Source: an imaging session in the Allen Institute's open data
# First day on a brain–computer interface: the chosen neuron often fires before the lick, as the cells around it fire less

A mouse on its first day of training had one neuron in its motor cortex wired to a water spout. The more the neuron fired, the faster the spout approached. Within twelve minutes the cell had roughly doubled its activity, a larger gain than in any of the 269 cells around it, and the spout was arriving over a second sooner. That looks like a textbook case of learning to control a single cell.

Yet the neuron had been just as active in one of two brief rests before the main run. Its extra firing was not confined to the moments when it could move the spout, and the mouse earned water no faster. What the cell followed most clearly was the animal's own action: it often rose about 0.3 seconds before the tongue touched the spout, as the surrounding population began to fire less. The session shows a local circuit organised around licking and drinking, with little sign so far of the task.

## The circuit and the experiment

Layer 2/3 of primary motor cortex is a network of sparsely active excitatory pyramidal cells and local inhibitory interneurons. It combines input from sensory cortex and thalamus and passes the result to the output neurons of layer 5. Tying reward to one of its cells, the "conditioned neuron", lets the experimenter know exactly whose activity ought to change. Using this task, Daie and colleagues (2026, bioRxiv preprint) found that the conditioned neuron's activity roughly doubles within 40 trials while most other cells change little.

Here the animal was a head-fixed, water-restricted female, 20 weeks old. Her excitatory (Camk2a) neurons carried the calcium indicator GCaMP8s, tethered to ribosomes to concentrate it in cell bodies. A two-photon microscope followed 270 neurons at 58 frames per second, 120 µm deep, near the top of layer 2/3. Activity is given as ΔF/F, the fractional brightening above baseline, or as calcium events, sharp rises that mark bouts of spikes. The median cell produced two detectable events a minute.

Each trial began with a tone, with the spout, or port, out of reach. The conditioned neuron had ten seconds to bring it in. The port then waited until the mouse licked, which released water. From trial 8 the water flowed for 50% longer. The next trial began three seconds after the neuron had briefly gone quiet. The mouse completed 50 trials, after a false start of three rewarded trials. Three rest periods of about 45 seconds were also recorded, two before the main run and one after. Below, "early" means trials 1–20 and "late" means trials 31–50. All measurements come from this one session in one mouse.

## The conditioned neuron rose, but only back to its resting range

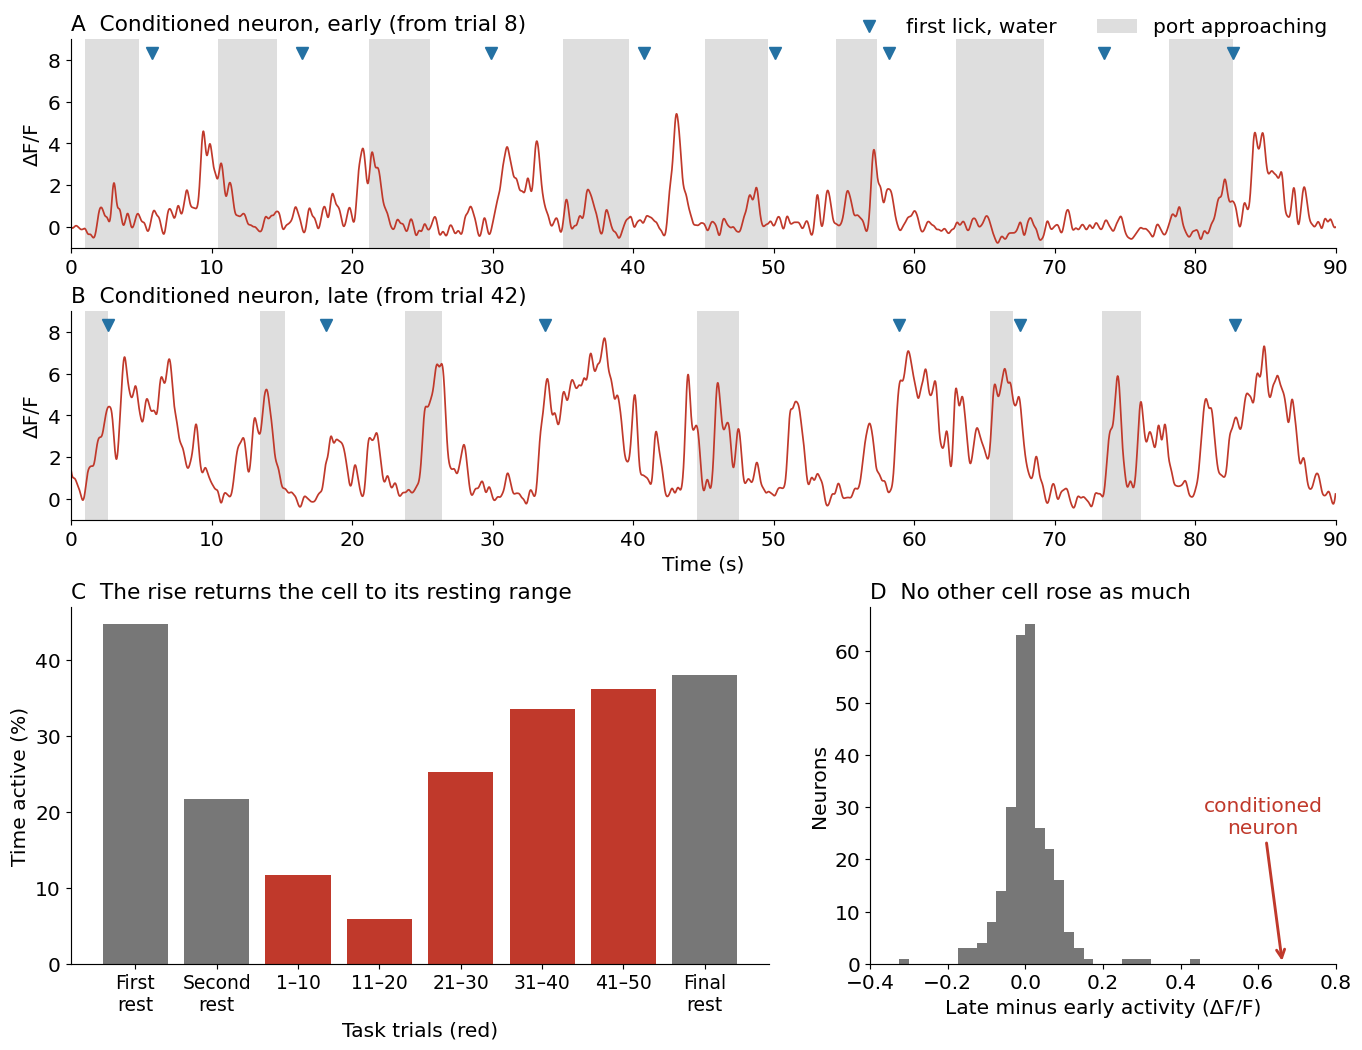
The conditioned neuron's mean ΔF/F climbed from 0.8 early to 2.1 late. Its bursts became only slightly more frequent, from 9 to 11 a minute, but their median length doubled from 1.0 to 1.9 seconds and they grew taller (A, B).

The change was selective. The focus drifted during the session, brightening some cells and dimming others. With each cell measured against its own baseline in each period, the conditioned neuron's rise shrinks to 1.7-fold, a gain of 0.66 ΔF/F, but remains the largest of all 270 (D). The runner-up gained 0.44, and a few cells matched the rise in proportional terms. The median cell and the ten nearest neighbours gained essentially nothing. The background glow around the cell fell, so stray light does not explain the rise, and the brain moved slightly less as the session went on.

The rest periods change the picture (C). The neuron was clearly active 45% of the time in the first rest, before any trial, and 22% in the second. That fell to 12% in trials 1–10 and 6% in trials 11–20. It then recovered, reaching 36% in the last ten trials and 38% in the final rest. The apparent learning curve is the rising side of a dip.

Two mechanisms could produce this. Reward may have strengthened the inputs to this cell, which would explain why it changed almost alone. Alternatively, the attentive state of a thirsty mouse in a new situation may have held down a normally busy neuron, which recovered as the animal settled and drank. The rest periods were short, and the cell was presumably chosen because it was active, so the first of them may overstate its usual level. Training took the neuron beyond its level in the second rest, but not the first.

## The extra firing was spread across the whole trial

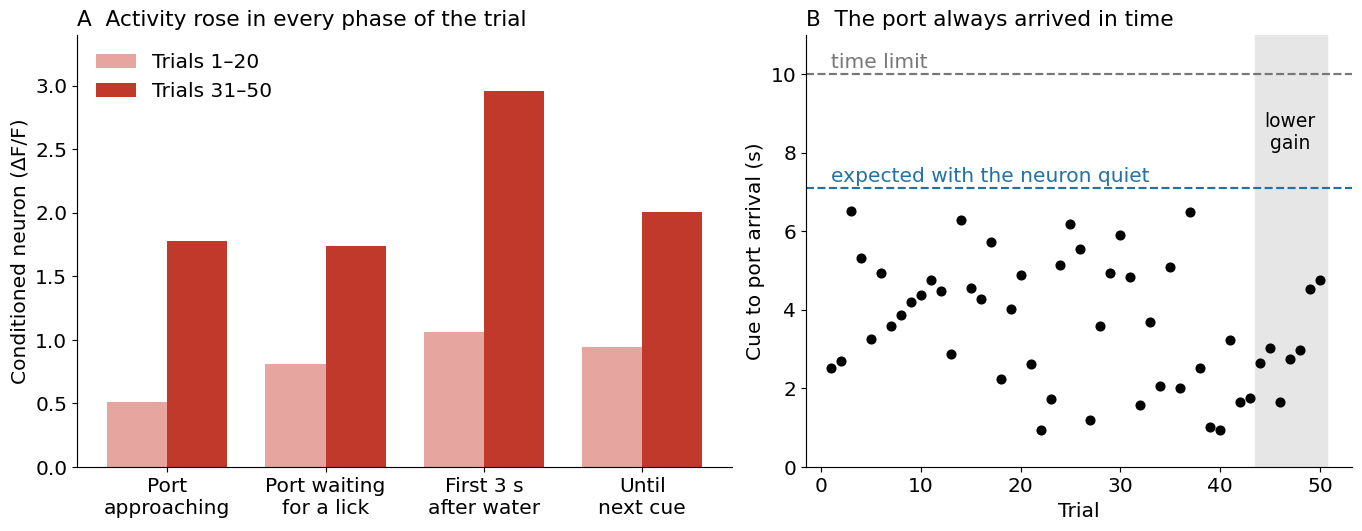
The neuron's firing could earn water only between the tone and the port's arrival. Its ΔF/F in that window rose from 0.5 to 1.8. But it also rose from 0.8 to 1.7 while the port sat waiting, and from 0.9 to 2.0 between trials. The cell was most active in the three seconds after water, where it went from 1.1 to 3.0 (A).

The port's mean travel time fell from 4.3 to 3.0 seconds, even though the coupling between neuron and port was weakened for the last seven trials (B). Better timing contributed nothing measurable. Replayed through a model of the port that closely matches its real travel times, the neuron's late activity delivers it in 2.5 seconds when started at the tone and in 2.6 seconds when started at a random moment (p = 0.36). Two observations do lean towards early learning. The approach window showed the largest proportional gain, and the neuron jumped by more than 1 ΔF/F just after the tone on eight late trials, against two early ones.

There was little pressure to do better. The threshold for moving the port lay within the noise of the fluorescence signal, so the port crept forward even when the neuron was quiet, fast enough to arrive in about seven seconds. The mouse could hardly miss, and never did. Nor did she exploit the faster port. She left it waiting for a median of 2.2 seconds, once for 18, and collected 4.4 rewards a minute early and 4.0 late. When water comes regardless, and often seconds after the burst that brought the port in, a reinforcement signal has little to say about when a cell should fire. That may be why the change was so diffuse.

## The conditioned neuron often fires just before the lick

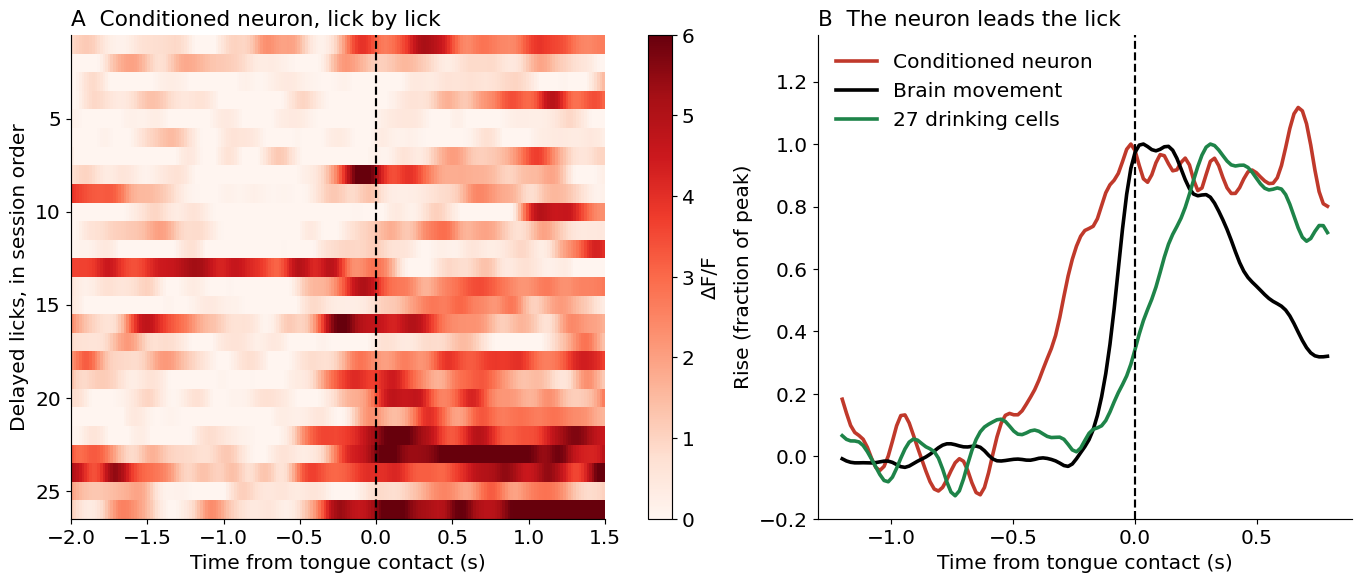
The novice's hesitation separates the port's arrival from the decision to lick. On 26 trials she waited more than two seconds before touching it. The conditioned neuron averaged about 0.9 ΔF/F during those waits, dipped to 0.35 about a second before contact, and then climbed to 2.0 in the final 0.3 seconds (p < 0.001).

Three things happened in sequence (B). The neuron reached half of its rise 0.29 seconds before contact, with a 95% interval of 0.09 to 0.34 seconds. The small jolt of the brain that accompanies licking followed, 0.07 seconds before contact. The cells that respond to drinking came last, at or just after contact. The neuron was already rising before the jolt, so the jolt did not create the signal. Only six to ten other cells rose before contact, where chance would give about three.

The link was loose (A). A clear rise preceded 15 of the 26 delayed licks: three of eight in the first 20 trials and 12 of 18 afterwards. Of the 26 bursts that began while the port was waiting, 11 were followed by a lick within 0.6 seconds, where chance predicts about three. Across the session, nearly half of all bursts began more than two seconds from any lick.

The cell may receive drive related to starting a movement, perhaps of the paws or posture, since licking itself declined while the cell's activity grew. If so, the mouse needs no new pathway to reach it and need only do more of something she already does. One rival remains open. Bursts kept sending commands to the port's motor after it arrived, and any resulting twitch could have prompted the lick. Later licking bouts, made when the neuron no longer drove the motor, were preceded by a smaller rise that was not statistically reliable.

## One cell in ten responds to drinking, and the response fades

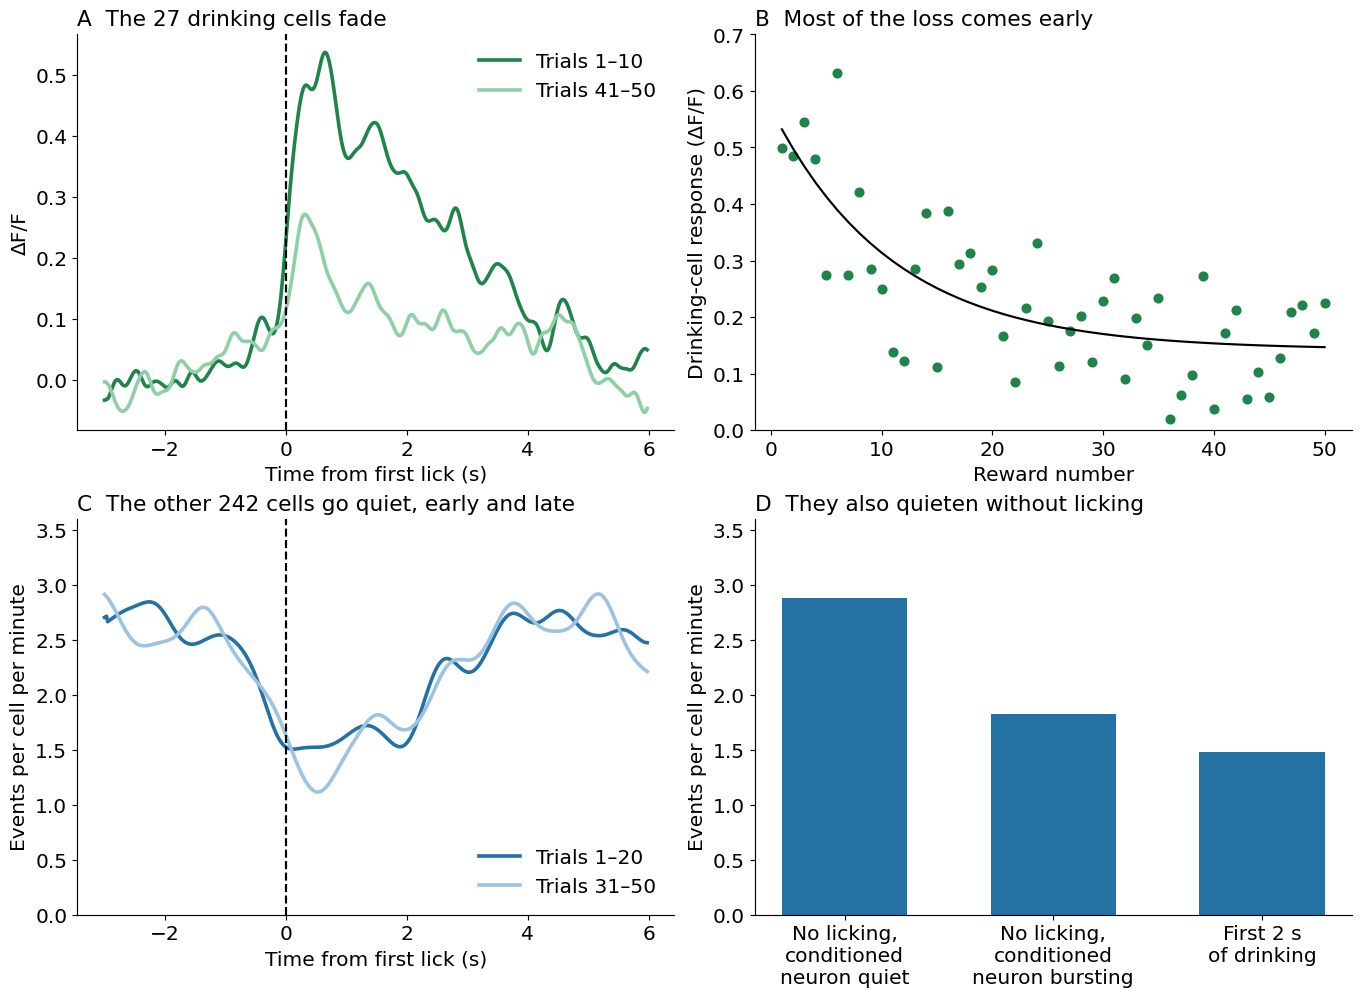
The task's own signals excited almost none of the other 269 cells. The tone and port withdrawal activated four and the port's arrival two, where chance would give about three. The rewarded lick activated 27, or 10%, against about five by chance. These "drinking cells" were scattered across the field, and 20 of them peaked within a second of contact. Cells picked on half of the trials responded again on the other half. Because water always came with a lick, they could be signalling taste, touch, mouth movement or reward itself.

Their response did not last, even though the rewards became larger (A, B). Over the two seconds after contact it averaged 0.41 ΔF/F in the first ten trials and 0.16 in the last ten. It declined in 23 of the 27 cells, with a time constant of roughly 10 to 20 rewards, or a few minutes. What remained was mostly a brief peak at contact. Over the same trials the conditioned neuron's activity after water roughly tripled, so the cortex was not simply becoming unresponsive.

The mouse also licked less, from 9.4 contacts after each reward to 3.1. The number of licks does not account for the fade. Among trials with six to nine contacts, the response was 0.42 in the first ten trials and 0.15 in the second half of the session. Focus drift probably exaggerates the loss, since the cells that dimmed lost about three-quarters of their response. But those that brightened still lost a third to a half.

Lee and colleagues (2022, eLife) found that pyramidal cells in motor cortex respond to a novel reward and have habituated after a week of conditioning, while VIP interneurons respond more reliably. This session suggests that a similar loss can occur within minutes on the first day. A plausible mechanism is an input that signals surprise or arousal and weakens as water becomes predictable. Gentler licking or declining thirst would look much the same, and the run ended with the mouse leaving the port untouched for 18 seconds.

## The rest of the population fires less around the lick, and this does not fade

As a group, the remaining 242 cells did the opposite (C). Their event rate fell from 2.6 per cell per minute to 1.5 in the two seconds after contact, a drop of 42%, and it fell on 44 of the 50 trials. The rate was already down by at least a fifth in the last half second before contact, so water is not what starts the fall. It recovered after about three seconds. With the drinking cells included, the population still produced 22% fewer events: about six cells in ten fired less and three in ten more. Individual cells fired so rarely that only 20 showed significant suppression on their own.

Some apparent suppression here is optical. Average brightness alone would mark a third of all cells as suppressed during drinking. But cells dimmed by about 4% even on trials without any event, in a pattern matching their sensitivity to focus, which indicates that the brain shifts in depth as the mouse drinks. So small a dimming would hide fewer than a tenth of the calcium events. The largest events dropped as much as the rest, and cells that the focus shift tends to brighten also lost a third of their events.

The suppression was as deep late (45%) as early (39%), although the drinking cells had lost about half their response. It is therefore unlikely to be inhibition recruited by those cells. A signal tied to movement onset fits better. In the tongue region of premotor cortex, fast-spiking interneurons fire before pyramidal cells at the start of licking (Giordano and colleagues, 2023, Journal of Neuroscience). Similar inhibition could act here, or an excitatory input present during stillness could be withdrawn. No interneurons were recorded, so both are guesses.

## The majority also quietens when the conditioned neuron bursts

The same opposition appeared far from any lick (D). The 242 cells produced 2.9 events per minute while the conditioned neuron was quiet and 1.8 while it was bursting, 37% fewer (p < 0.001). The contrast was clearest late in the session, at 3.5 against 1.8. The drinking cells barely changed during these bursts. The majority's rate also dipped after the tone and rose one to three seconds after the port arrived, moments when the conditioned neuron tended to be starting and ending a burst.

This does not look like one cell inhibiting its surroundings. The distant half of the population was affected at least as much as the nearby half. The conditioned neuron also had no close partner, as its best correlation with any other cell was only 0.22. During its bursts 45 cells fired significantly less and only five more, close to chance. The image did jitter roughly a third more at these times, which hints at small body movements that the lick sensor could not see.

The simplest reading is that this patch of cortex alternates between two states. In one, perhaps stillness, many cells fire occasionally. In the other, perhaps movement, they are damped and the conditioned neuron, almost alone in this field, fires hard. Without video of the mouse, the link to movement remains an inference.

## One trial leaves little trace on the next

Strong firing after water carried a cost, because the next trial could not start until the neuron stopped. The pause lasted a median of 8.1 seconds after the stronger half of its responses and 4.8 seconds after the weaker half. That dependence is built into the task, and it was the only strong link between trials. Once the slow trend is set aside, the neuron's activity after one reward did not predict how quickly it delivered the next (r = −0.03), and a fast trial was no more likely to follow another (r = 0.07). Its activity grew over minutes, though 50 trials, all rewarded, could not reveal a small effect of each success.

The drinking cells showed a hint of shorter memory. Their response was about 20% larger when the previous reward lay more than the median 13.6 seconds in the past (p = 0.02). That would fit an adapting input that partly recovers between drinks, but it was one of many comparisons and needs repeating.

## What this first day shows

In this novice, upper layer 2/3 already had a consistent arrangement around action. One very active cell often led the lick, the bulk of the population fired less, and a tenth gave a response after contact that faded within minutes. Outside that one cell, the tone and the port had almost no excitatory representation. Against that background, the conditioned neuron's rise may be the first, largely untimed stage of learning, in which the animal spends longer in a state that happens to drive the cell. It may equally be a return to normal. A perfect hit rate and a top-ranked increase cannot tell these apart. That would take a session in which the port stays still unless the neuron fires, compared with one in which water arrives independently of it.

